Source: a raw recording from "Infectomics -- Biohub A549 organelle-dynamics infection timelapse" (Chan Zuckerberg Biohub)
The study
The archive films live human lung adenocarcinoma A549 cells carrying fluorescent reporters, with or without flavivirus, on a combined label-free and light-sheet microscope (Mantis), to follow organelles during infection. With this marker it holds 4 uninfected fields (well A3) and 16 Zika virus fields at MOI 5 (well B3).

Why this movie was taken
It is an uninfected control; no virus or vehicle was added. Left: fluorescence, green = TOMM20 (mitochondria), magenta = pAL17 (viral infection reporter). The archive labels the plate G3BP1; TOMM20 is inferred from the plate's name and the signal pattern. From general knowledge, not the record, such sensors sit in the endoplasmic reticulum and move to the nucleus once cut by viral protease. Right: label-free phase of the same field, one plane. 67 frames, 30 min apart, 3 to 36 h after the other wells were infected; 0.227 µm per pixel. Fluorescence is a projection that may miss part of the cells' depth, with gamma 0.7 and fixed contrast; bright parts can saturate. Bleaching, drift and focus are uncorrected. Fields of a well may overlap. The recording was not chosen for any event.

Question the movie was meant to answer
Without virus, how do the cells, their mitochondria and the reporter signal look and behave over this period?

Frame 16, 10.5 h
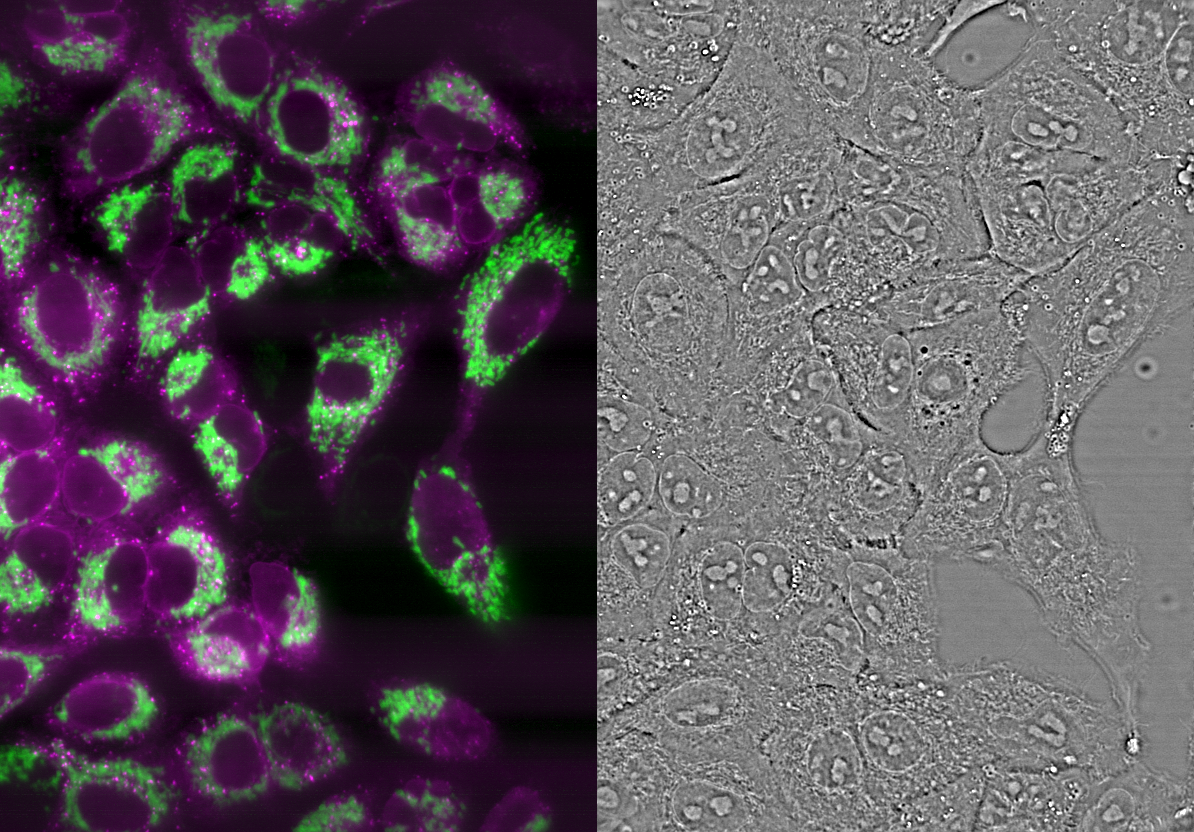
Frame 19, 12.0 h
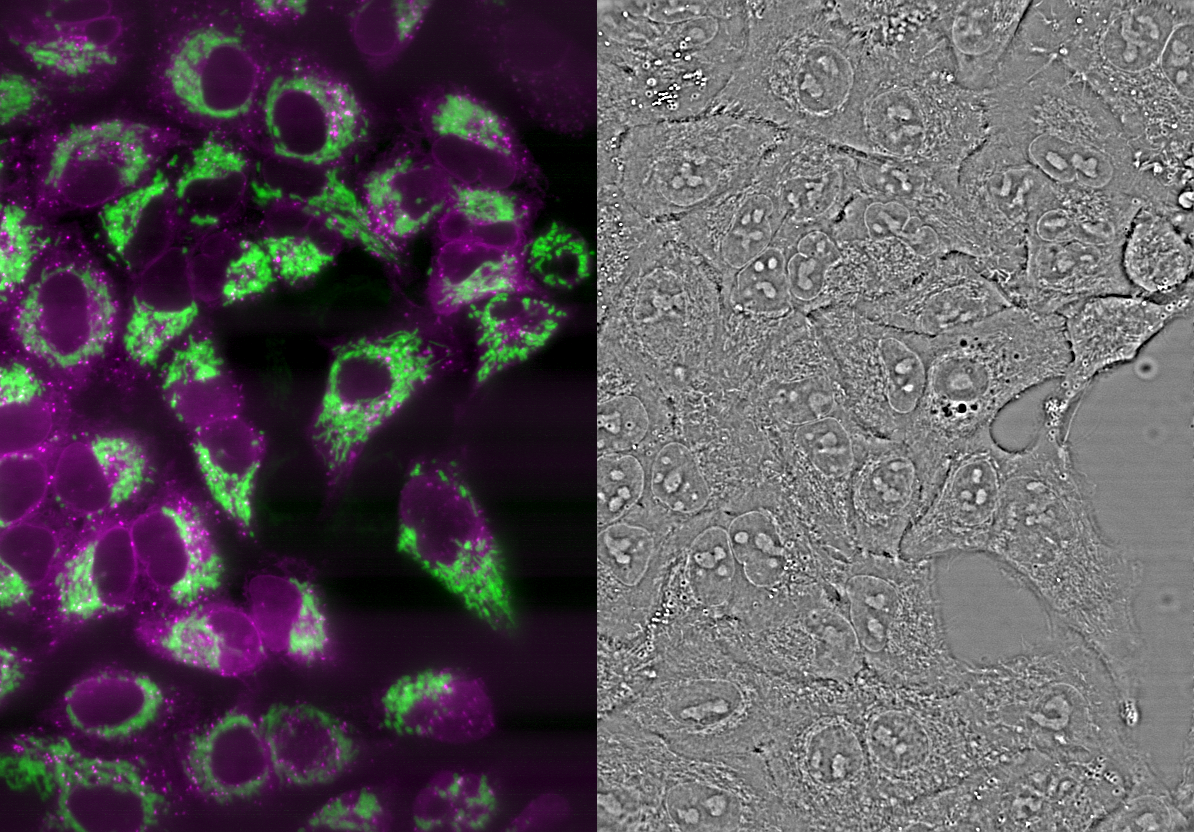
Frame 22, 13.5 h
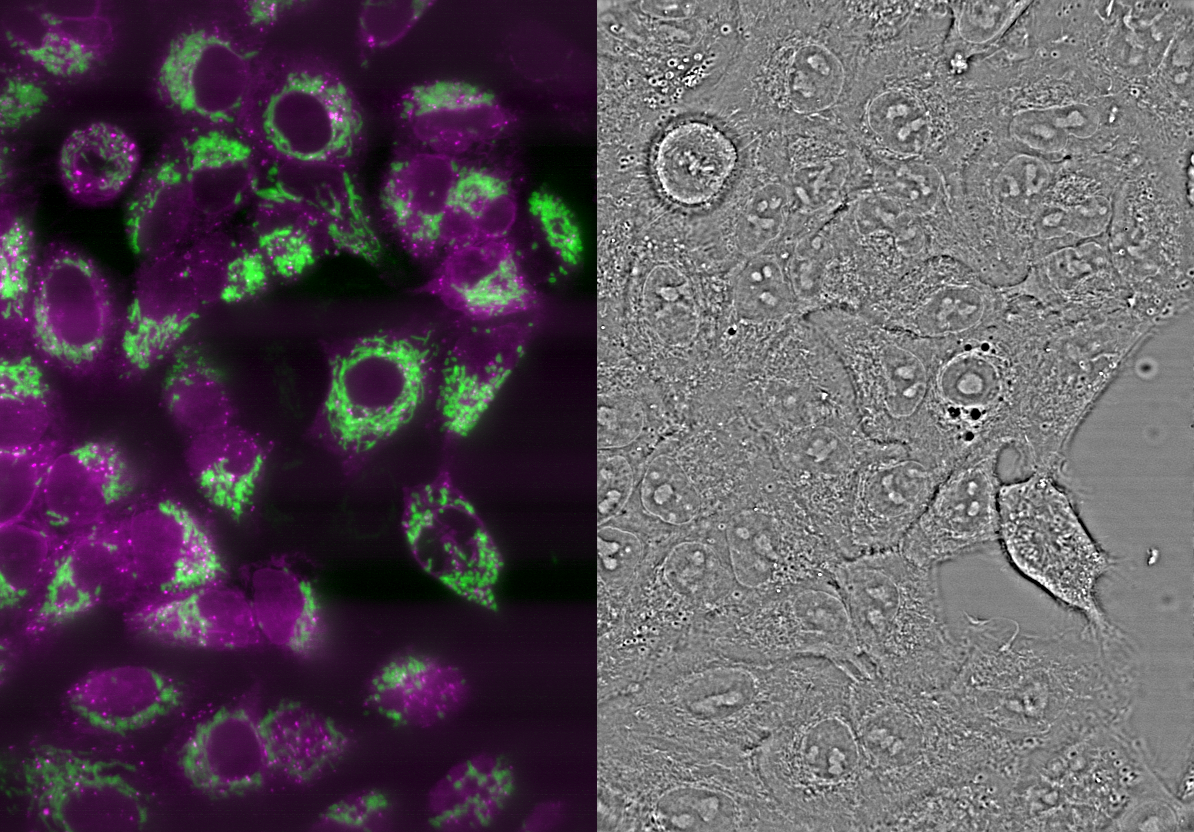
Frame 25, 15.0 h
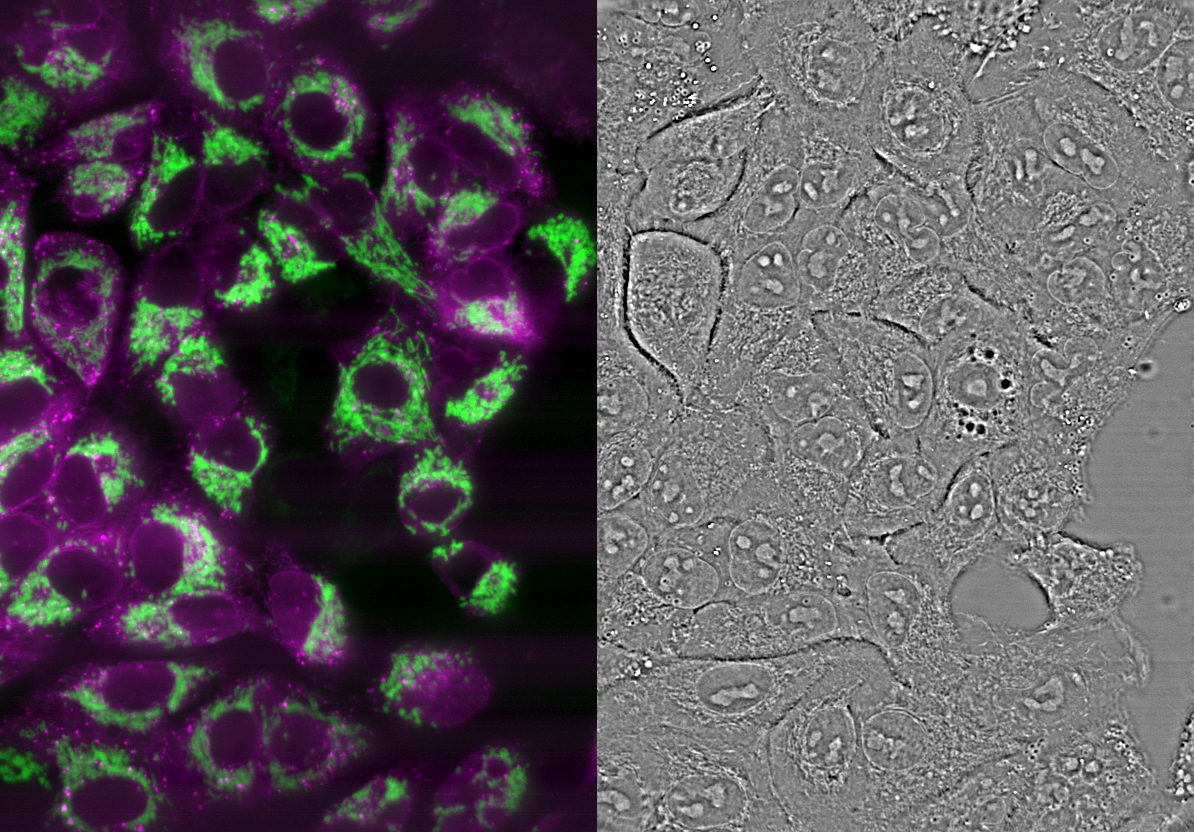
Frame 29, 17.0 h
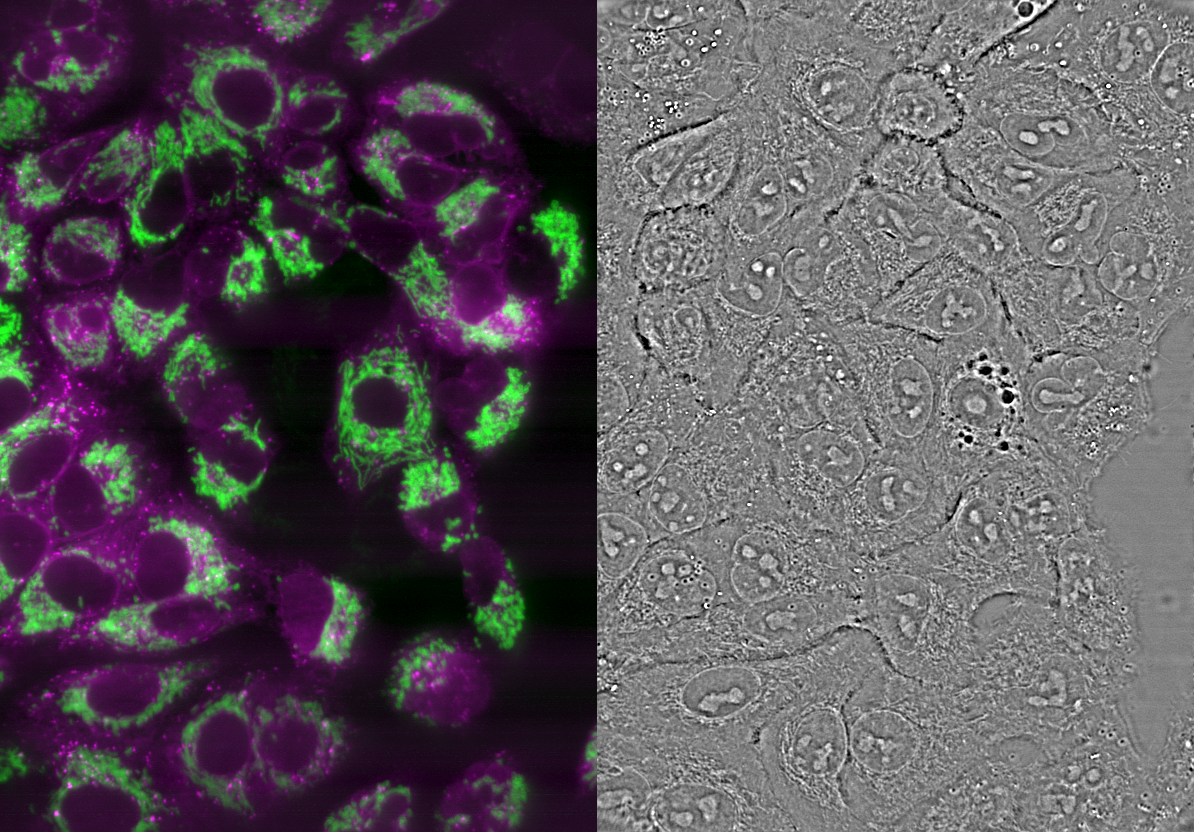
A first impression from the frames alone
One uninfected cell builds a lasting, one-sided cluster of large vacuole-like bodies and is never seen dividing. Frames: small dark bodies appear beside the nucleus by about 10.5 h. They grow to almost 4 µm by 23.5 h (notes) and stay on part of the nuclear circumference to 36 h, regrouping into fewer large and many small ones. The largest match round voids in the TOMM20 network, and the cell divides at no point in 33 h. Knowledge: swollen endosomes, macropinosomes or methuosis-like vacuoles are fluid-filled and can fuse, while lipid droplets are denser than cytoplasm. Inference: endolysosomal fusion outpaces fission, for example through low PIKfyve activity, or macropinosomes fail to mature. The cell survives, so this is not a rapid vacuolar death. Cell-cycle exit could be cause, consequence or coincidence.

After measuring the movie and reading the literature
A few uninfected cells slowly fill with vacuoles
In one uninfected well, five cells in three of four filmed areas slowly gathered round, probably watery sacs beside the nucleus and were still there at the end, and at least one of them seems to have been born from a division about 20 hours before its sacs appeared.

First, what could not be tested: the contents, membrane origin and cause of the bodies. There is no lysosome, endosome, lipid, fluid-uptake or cell-cycle label, and the phase is one filtered, uncalibrated plane. Absence in infected wells and any excess of non-dividing cells also remain untested, for lack of sampling and of a comparison rate.

The reported cell is real (n = 1 in the main movie). Round dark bodies are present from about 4.5 h, earlier than stated, and their largest reaches 4.0 µm at 22.5 h. They lie above, right of and below the nucleus, with almost none on its left. Segmented area falls again after 22.5 h, so "lasting" is right but continued growth is not shown. No division was seen in the frames viewed.

The bodies are probably watery vacuoles. They are dark from small size while the nucleolus is bright, and one flattens between two nuclei. Against this, they are darker than cell-free medium, which filtering can explain but which keeps dense lipid with distorted contrast at about 20%. They exclude mitochondria much more than shifted positions do.

Could the display have made this? The fluorescence is a projection, which can hide or dilute voids but is unlikely to create voids matched to independent phase bodies. The single phase plane can make bodies appear or vanish, so onset times and area changes are approximate.

The same appearance occurs in five cells in three of four uninfected fields, all in one well. Two of the five are binucleate or have a very large nucleus. Three of five were not seen dividing; one appears to be the daughter of a division at 9.5 h, with vacuoles about 20 h later; one lineage was unresolved. Cell-cycle exit is not required. Reporter load is not required either, as one of three measured cells has little of it.

In two overlapping infected movies, sampled at eight frames, no cluster passed the detector. That detector missed the target in two frames, so this is weak.

The first reader's endolysosomal or macropinocytic class is the best guess (about 60%); its PIKfyve and maturation mechanisms are untested. The record has no paper. The nearest opened result is drug-induced macropinocytic vacuolation of A549 (PMC9267113); vacuoles in surviving senescent cells are also known (PMC7948989). What remains new is a time course of slow vacuolation in five untreated cells: a new case of a known kind, and a reason to count controls before attributing vacuoles in this line to virus.

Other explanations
Lipid droplets or other dense bodies imaged with inverted contrast (about 20%): large dense droplets scatter strongly and could break the phase reconstruction, and the core being darker than medium leaves room for this. Against: dark already at 0.7-1 µm and opposite to nucleoli. BODIPY or calibrated index needed.
Dilated ER, paraptosis-like (about 15%): no reporter rim, but blur makes that weak; mitochondria stay filamentous and the cells survive.
Objects above or below the cell, or focus artefact (together under 5%): against, matching TOMM20 voids and persistence for many frames while neighbours look normal.
As for cause, all untested:
Reporter load: not required, since 1 of 3 cells measured (large nucleus) has puncta of 41 against a field value of 191 at frame 5.
Light dose, medium ageing, crowding: open; all five cases grow during the recording.
Senescence or polyploidy: 2 of 5 cells are binucleate or have a very large nucleus; no marker and no comparison rate.

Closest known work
Nearest opened: PMC9267113 (passages). Jaspine B induces vacuoles in A549 within 4 h, attributed to macropinosomes by Lucifer yellow uptake, with cytotoxicity. Same cell line and structure class; differs by drug, speed and outcome.
PMC7948989 (passages): senescent cells form vacuoles by LY6D-dependent macropinocytosis that supports survival; senescence vacuoles known since the 1970s. Differs: overexpression or induced senescence, U2OS in the passages read.
PMC6199859 (passages): staurosporine-induced, mostly non-dividing polyploid A549 cells; no passage matching 'vacuol' returned.
PMC10669708 (passages): optical diffraction tomography of persistent vacuoles after engulfment in therapy-induced senescent cells; engulfment not seen here.
Abstracts only: PMC10803372, PMC6150535, PMC11171791 (PIKfyve loss and vacuoles); PMC7851083, PMC4329815 (RAS, macropinocytosis, methuosis); PMC9555206 (Zika-induced vacuoles in neural progenitors).
Left as new: only a label-free time course of slow vacuolation in 5 untreated, uninfected A549 cells, to the extent of these searches.

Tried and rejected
Nuclear area by TOMM20 hole: failed in frames 1-10 and merged vacuole voids with the nucleus near frames 40-45; no nuclear growth claimed.
First blob detector fired on debris and edges. The clustering detector missed the target at frames 30 and 40 and flagged nothing in the infected fields. A disc-sum scan gave tops of 26.6, 33.2 and 25.4 µm² in the three positive control fields, 13.4 in A_3_001001 and 11.7 and 8.2 in the infected fields; the last three sets of sites were not inspected closely.
Reporter and vacuoles: no rim. Reporter exclusion is inconsistent: large bodies in the binucleate cell show log(core/ring) -0.27 against -0.01, but profiles are flat over the bodies in the target (118 against 118) and nearly flat in the binucleate cell. The target's reporter ratio in a check was invalid (zeros).
Reporter puncta fall in 2 of 3 cells (target 413 to 163, field 215 to 171; binucleate 504 to 185, field 165 to 154; frames 5 to 67); no matched bright cells, so bleaching or regression to the mean is not excluded, and no claim is made.
Bright bodies near the target rise from 0-3 to 7 by frame 18; these may be rims between dark bodies, not checked.
Fusion and fission: not resolvable at 30 min.
The nucleolus box in a check missed its mark; replaced in a check.
An earlier wording, that the dividing lineage had divided 'a few hours' before, was wrong; it is about 20 h.

